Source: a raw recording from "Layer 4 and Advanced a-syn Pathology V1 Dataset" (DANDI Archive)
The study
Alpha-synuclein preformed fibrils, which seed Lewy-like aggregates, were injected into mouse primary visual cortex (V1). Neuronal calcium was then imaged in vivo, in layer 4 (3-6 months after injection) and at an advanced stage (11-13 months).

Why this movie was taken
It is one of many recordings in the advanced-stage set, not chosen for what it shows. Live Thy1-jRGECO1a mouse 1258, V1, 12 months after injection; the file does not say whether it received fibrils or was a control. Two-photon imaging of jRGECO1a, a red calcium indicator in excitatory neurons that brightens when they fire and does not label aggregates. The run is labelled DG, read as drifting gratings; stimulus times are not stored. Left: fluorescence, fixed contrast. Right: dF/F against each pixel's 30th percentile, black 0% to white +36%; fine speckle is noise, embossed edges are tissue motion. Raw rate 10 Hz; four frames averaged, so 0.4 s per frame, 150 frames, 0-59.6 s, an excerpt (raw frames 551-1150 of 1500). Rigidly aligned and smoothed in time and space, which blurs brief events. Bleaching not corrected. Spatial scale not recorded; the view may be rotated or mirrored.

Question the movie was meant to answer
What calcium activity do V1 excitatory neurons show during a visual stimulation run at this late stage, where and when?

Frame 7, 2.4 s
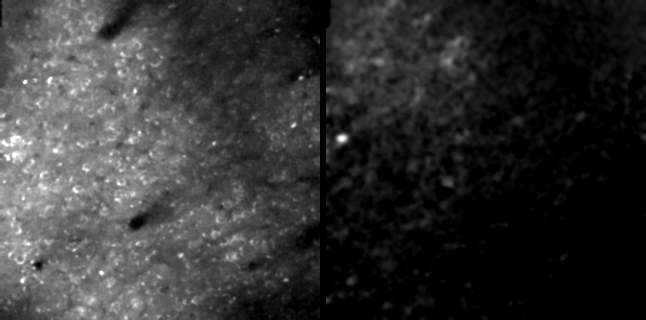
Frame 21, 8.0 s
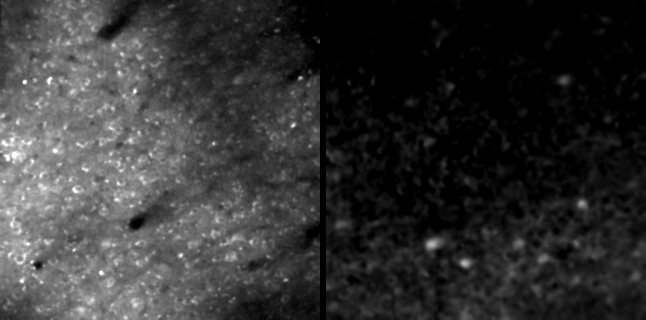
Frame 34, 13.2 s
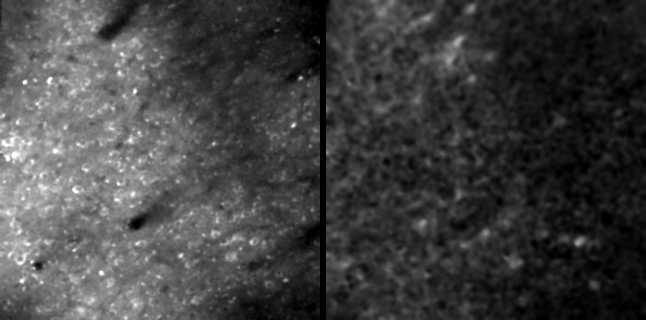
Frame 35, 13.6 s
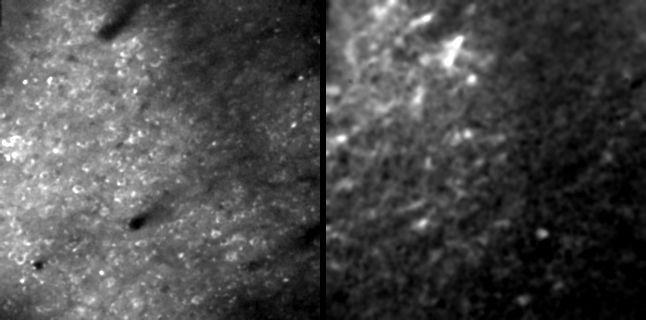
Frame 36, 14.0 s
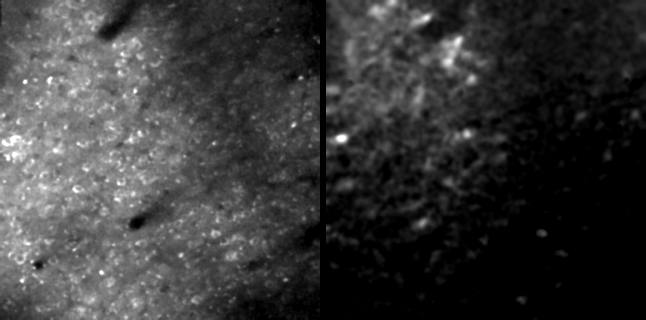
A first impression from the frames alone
The rise-and-collapse recurs near 0.1 Hz, in the range of vasomotion, and may be vascular oscillation interacting with the stimulus. Seen: rises peak at about 2.8, 13.6, 26.0, 38.4, 46.4 and 58.0 s, at intervals of about 10.8, 12.4, 12.4, 8.0 and 11.6 s. A dip follows each, entering from the darker side and recovering there first. The rise's brightest streaks include some flanking the upper vessel and a bar roughly parallel to it. Established: cortical arterioles oscillate near 0.1 Hz, repeated sensory stimulation can entrain them, and overlying blood shades two-photon signals. Inference: a vessel narrowing and then widening could lift its own shadow and then dim the field. The notes weigh blood absorption for the dips but not a slow vascular rhythm for the whole sequence. Compact bright cells within the rise argue for a neuronal part, so both may coexist, perhaps with neurons and vessels locked together.

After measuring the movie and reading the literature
Brief cortical bursts precede vessel widening and dimming
Six times in a minute, one corner of this mouse's visual cortex lit up for about half a second in the same pattern, and about a second later one nearby blood vessel looked 5 to 10% wider and the picture dimmed, so a vessel narrowing first did not cause the flashes, although blood may well cause part of the dimming.

What is missing comes first: there is no inert fluorophore, stimulus clock, behaviour or LFP, so cause is untested, and everything below is one movie with six events.

Six of six times, the upper-left of this V1 field brightened and the field then dimmed, at 2.8, 13.6, 26.0, 38.4, 46.4 and 58.0 s. The rise maps repeat in fine detail (mean r 0.44, against -0.02 with non-event frames) and residual shifts stay below 0.6 px. Undoing the time smoothing, each burst is about one 0.4 s frame. The mean rate is near 0.1 Hz, but five intervals and an uncorrected p of 0.037 do not show an oscillator.

The first reader proposed that a vessel narrows, lifting its shadow, then widens. Narrowing was not seen: the upper vessel stays within 0.98-1.02 up to the peak in 6 of 6 events, by a measure that uniform brightness changes cannot move. In the upper right the mean rises while structural contrast falls, 6 of 6, which a lifted shadow would not do. In the upper left two of six events rise proportionally, so that region alone is not decisive. Bars beside the vessel, invisible in the mean image, gain 28-39%. I infer calcium in neuropil and processes; that the bars are obliquely cut dendrites is a guess.

Widening afterwards was seen in one vessel of three: 5-10% at 0.8-1.6 s after each burst, 6 of 6. The other two vessels do not exceed a simulated measurement bias. Dimming at lower right is close to proportional in 4 of 6 events, and static spots there dim about as much as neuropil, as absorption by blood would give. At lower left 5 of 6 dips are mainly diffuse loss, so neuronal silence or lost out-of-focus light is mixed in. The fall starts within one frame of the burst, fast for a vascular response.

The trigger is unknown. A 4 s fold is above chance, but so is 12 s, and event times do not beat a renewal null. A regression of vessel area on bursts did not beat its shifted null, so a vascular rhythm that does not narrow first is not excluded. The sequence was seen in 0 of 5 other movies, all other fields.

The record reports none of this and no paper was found. The nearest opened work, PMC12119086, already establishes vessel-linked dimming in two-photon imaging of V1; PMC5604087 is the precedent for an abnormal burst. The practical message is ordinary: dips after bursts should not be read simply as neuronal silence.

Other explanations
1. First reader's form, a ~0.1 Hz vasomotor cycle that narrows (lifting a shadow) and then widens: ~7%. Against: no narrowing in vessel A in 6 of 6, upper-right contrast falls as the mean rises in 6 of 6, vessel A varies 0.016-0.017 outside events. For: mean rate ~0.1 Hz; a burst-train regression explained 0.78 of vessel A variance, no better than the shifted null's 95% point of 0.78, so event-locking over rhythm is not proven; unseen surface vessels could behave differently.
Alternatives for what triggers the burst (exclusive of each other, conditional on it being neural):
2. Grating response in one retinotopic patch: ~45%. For: UL and LR fold at 4.0 s (variance 0.19 and 0.08, phase-random p<1/300, 13 periods tried); neuropil grating responses are known. Against: 12 s folds too, the events' R on a 4 s grid is 0.83, under the null's median best R of 0.90, and the mean field has no 0.25 Hz excess (p=0.595).
3. Arousal, whisking or locomotion: ~35%. No behaviour record.
4. Focal interictal-like discharge: ~12%.
Artefacts: 5. focus or lateral motion, <5% (frame correlation 0.945-0.958 through events). 6. Screen light leak, <2% (rise is structured and absent in LR).
7. The dip as neuronal silence alone: ~20%. For: LL diffuse loss, very fast onset (next 0.4 s frame). Against: static spots in LR dim about as much as neuropil (10.6 against 11.4%).

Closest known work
Nearest: PMC12119086 (opened): GFP two-photon in mouse V1; gratings lower activity-independent fluorescence, vessel area explains much of its variance, often as broad shading from vessels nearer the surface. Same: widening with dimming, which already covers the dip. Left as new: only that here a repeated local burst precedes it, in one movie.
PMC11023696 (opened, 23): cites spontaneous ~0.1 Hz vasomotion, shows 0.25 Hz visual entrainment by vessel-shadow imaging. Differs: frequency-locked, widefield/fibre, no discrete bursts.
PMC5604087 (opened, 28): interictal-like events at >0.1 Hz in GCaMP6 lines, seen in two-photon field averages and possibly mainly in neuropil. Differs: usually absent or weak in visual cortex, large area, other lines, LFP available.
PMC5550430 (opened, 29): picrotoxin V1 interictal events are local standing waves with a fixed map. Differs: induced, far larger, no surround decrease.
PMC5223162 (opened, 34): bicuculline V1 spikes recruit nearly all neurons in two-photon. Differs: induced, whole field.
PMC8643497 (opened, 22): striatal fibrils raise activity and whisking-related synchrony in S1. Differs: no focal bursts, no vessels.
PMC5519560 (abstract only, 24): V1 neuropil responds reliably to gratings, an ordinary source for the rise.

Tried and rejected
Half-height width of vessel A begins to rise at -0.4 s, which would put widening with the burst, but bright bars beside it bias the half level. The ratio area has a bias under additive change: simulation explains all of vessel C's and more than all of B's widening, so both were withdrawn; at the burst peak the same bias would mimic narrowing (0.914) yet 1.02 was observed for A. LR's early fall: partly time smoothing; after deblurring a small variable early decline remains. Stimulus period: 4, 10.8 and 12 s all fold above null, unresolved. Brightness-contrast slope across movies (0.16-1.07) was too mixed by cell activity to classify dips. The split rise/dip detector also fires between events. Mean-field 0.25 Hz reached p=0.010 only in 1167, global p 0.48. Mouse 1215 had a high-frequency excess (0.5 Hz, global p 0.00), not pursued.

